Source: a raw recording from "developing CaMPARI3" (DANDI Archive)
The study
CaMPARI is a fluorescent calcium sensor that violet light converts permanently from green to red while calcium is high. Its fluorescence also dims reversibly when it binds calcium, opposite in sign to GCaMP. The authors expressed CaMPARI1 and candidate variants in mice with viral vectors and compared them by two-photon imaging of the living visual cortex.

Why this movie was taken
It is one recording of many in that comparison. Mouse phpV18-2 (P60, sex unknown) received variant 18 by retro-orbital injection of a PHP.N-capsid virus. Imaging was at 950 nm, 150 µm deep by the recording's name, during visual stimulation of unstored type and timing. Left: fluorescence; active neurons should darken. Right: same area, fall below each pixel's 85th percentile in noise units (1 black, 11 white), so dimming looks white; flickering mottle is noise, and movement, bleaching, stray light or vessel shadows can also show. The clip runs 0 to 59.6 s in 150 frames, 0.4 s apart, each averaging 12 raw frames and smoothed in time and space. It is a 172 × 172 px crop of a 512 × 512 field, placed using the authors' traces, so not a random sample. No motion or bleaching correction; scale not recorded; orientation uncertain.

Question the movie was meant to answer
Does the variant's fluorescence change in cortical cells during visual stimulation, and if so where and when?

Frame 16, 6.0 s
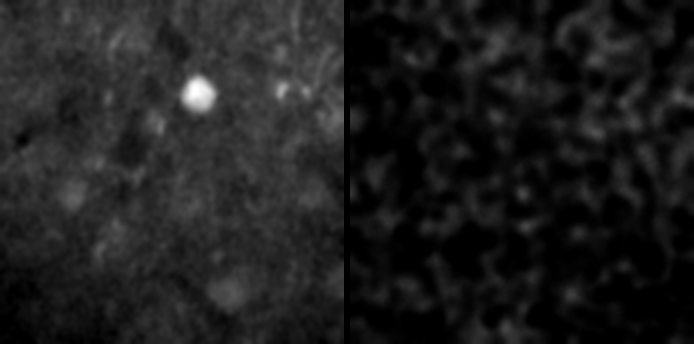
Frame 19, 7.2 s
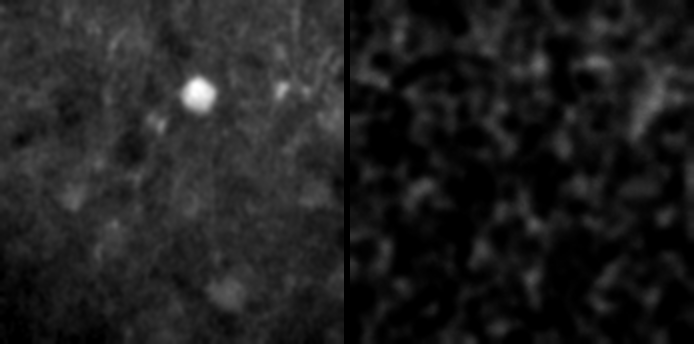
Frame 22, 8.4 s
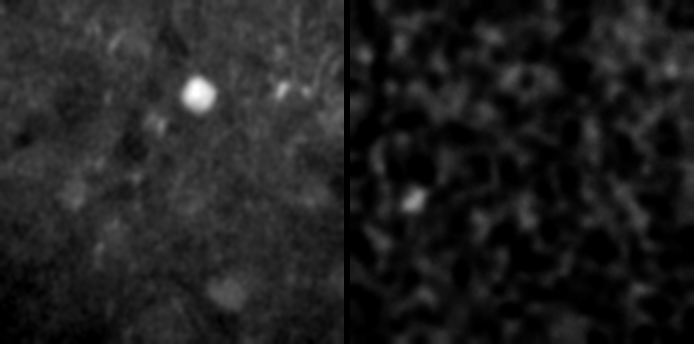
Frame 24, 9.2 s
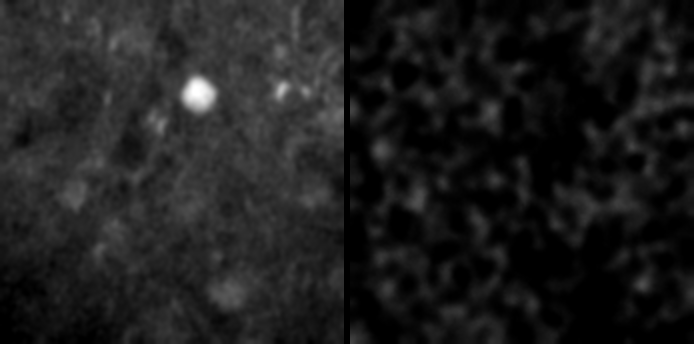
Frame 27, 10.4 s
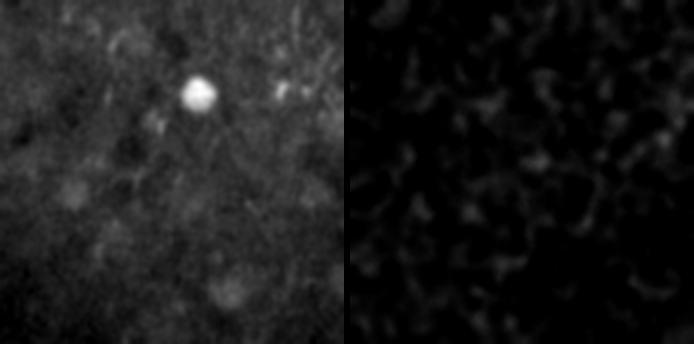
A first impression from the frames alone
Eight-second rhythm of field dimming that skips one beat. Seen: the notes place falls near 5.6, 13.6, 21.6, 29.6, 37.6 and 45.6 s, but no clear one near 53.6 s, and an extra dip at 49.2 s. The maps support this: diffuse deficit at 6.0, 14.8, 22.0-23.6, 30.4 and 38.8 s, and an almost empty map at 52.4-56.0 s. Inference: a repeating stimulus is the simplest drive, but the skipped beat and the off-rhythm dip would need a blank trial, a change in arousal, or a slow vascular oscillation that happens to look regular. Known: gratings can drive both neuropil calcium and blood absorption in this layer, so the sign alone does not identify the source.

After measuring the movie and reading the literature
Eight-second cortical dimming probably follows the visual stimulus
In one minute of one recording, a patch of mouse visual cortex dimmed by about one percent on six of seven beats eight seconds apart, in step with the stimulus cycle inferred from the recording's length and a related paper, but no stimulus times were stored to prove it.

What cannot be tested comes first: no stimulus log, whole raw trace, calcium-blind control or focal series was available. What is seen is a patch of visual cortex that dims as a whole, by about one to two percent, on 6 of 7 beats eight seconds apart in one 60 s clip.

The six falls fit a period of 7.993 s with 0.14 s scatter. A comb of sharp falls with free period beats noise (p=0.023), but a free-period sinusoid does not (p=0.146), and 11 of 17 detected falls are off the beat. None of five other movies shows the rhythm alone; pooled support depends on presetting an 8.0 s cycle and phase (p=0.026; p=0.35 with phase free).

The case for a stimulus rests on timing. A matching CaMPARI1 study used 4 s gratings, then 4 or 8 s gray, in eight directions, five times. Forty 8 s trials fill 9600 of this recording's 9640 frames, and all six half-falls lie about 4 s into that cycle, where a grating would appear if gray came first. This is inference.

The mechanism is untested. Calcium in axons and dendrites is favoured: falls are fast, four of six recover within 2.5 s (two take longer), upper-right neurites dim more than the field and two somata less on seven of seven beats, the former on six at the highest pedestal tried. Against it, the regions were picked by eye and the bright cell matches the field. Gratings also darken GFP through blood vessels, and uneven shadows remain possible.

The skipped beat is real in the field mean (-0.09%), yet within two SD of the others, so noise may explain it. One neurite bundle still dims on it, which makes a blank trial less likely. But other bright structures skip, and blocks chosen without that beat do not clearly respond. I claim this for one bundle on one trial only. The 49 s dip is one of three steep off-beat falls; its map resembles the beats (r=0.21), so it may share their source.

Processing: averaging 12 frames and smoothing by 0.4 s cannot alone make an 8 s period; simulated noise with the clip's own autocorrelation was the check. The excerpt was chosen for a cell's dip, not the field, but 60 s holds only seven beats, and a longer trace could weaken the rhythm. The left panel has no baseline step; the right panel's 85th percentile makes early dimming look larger because the clip slowly brightens.

Nearest known: strong, coherent grating responses in V1 neuropil with other indicators (PMC5519560). Left as new is only the inverted-sign CaMPARI case.

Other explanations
(1) Blood absorption locked to the same stimulus, about 20% as main source. For: gratings lower GFP brightness in two-photon imaging of V1 layer 2/3 (PMC12119086); 2 of 6 recoveries are slow. Against: fast falls; adjacent structures dim unequally. (2) Spontaneous or anaesthesia-related rhythm, vascular or neuronal, about 15%. For: 11 off-beat falls, p=0.146 with a free sinusoid, weak replication. Against: free-period comb p=0.023, 0.14 s jitter, clock phase at mid-cycle. (3) Focus shift, about 4%: cannot be measured in one plane; fine contrast falls with the field (HF step -2.2%, r=0.50), which dimming neurites also predict. (4) Laser or monitor light, about 1-2%: somata dim less on 7 of 7 beats. SKIPPED BEAT: state-dependent or direction-dependent failure, masking by a coincident brightening, or ordinary noise on one of seven beats; off-beat step SD is 0.68%, so -0.09% is under 2 SD from the mean of the others. A blank trial is made less likely by the neurite bundle but is not excluded. 49 s DIP: its map resembles the beat map (r=0.21, against -0.04, -0.04 and 0.03 for three other off-beat falls), so a neuropil event or an offset response is possible; steps at cycle starts are not consistently negative.

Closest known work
Nearest: PMC5519560 (opened): V1 layer 2/3 neuropil responds to moving gratings more strongly and reliably than somata, the difference larger under light anaesthesia; patches highly correlated (about 0.82). Same: field-wide, probably grating-driven, neuropil more than two somata. Differs: OGB and GCaMP6s, positive sign, stimulus times known. Left as new: only that a CaMPARI1 variant seems to show this with inverted sign. PMC9871923 (opened): CaMPARI1 dims in some V1 cells during 4 s gratings; somata only in passages read. PMC6202339 (opened at passages): CaMPARI2 in V1, 4 s gratings plus 8 s blank, neuropil subtracted at r=0.6. PMC12119086 (opened at passages): grating-evoked GFP decrease, the main rival. PMC4338011 (not opened, seen): isoflurane and V1 calcium ensembles.

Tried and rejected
241-frame cycle (9640/40): weaker comb in the main movie (rank 0.136 against 0.025), kept 8.0 s, but the choice matters for the pooled test. Sinusoidal phase agreement over six movies: not significant (p=0.22, 0.16). Block t-maps in other movies: not convincing (ranks 0.05-0.33). Response map of each beat against the others: weakly repeatable (r=0.08-0.26 on six beats, -0.03 on the skipped one). Bright cell as calcium-blind control: partly saturated, undecided. Independent selection of skip-resistant structures: failed outside the upper-right bundle. Matching the skip to a grating direction: order unknown.

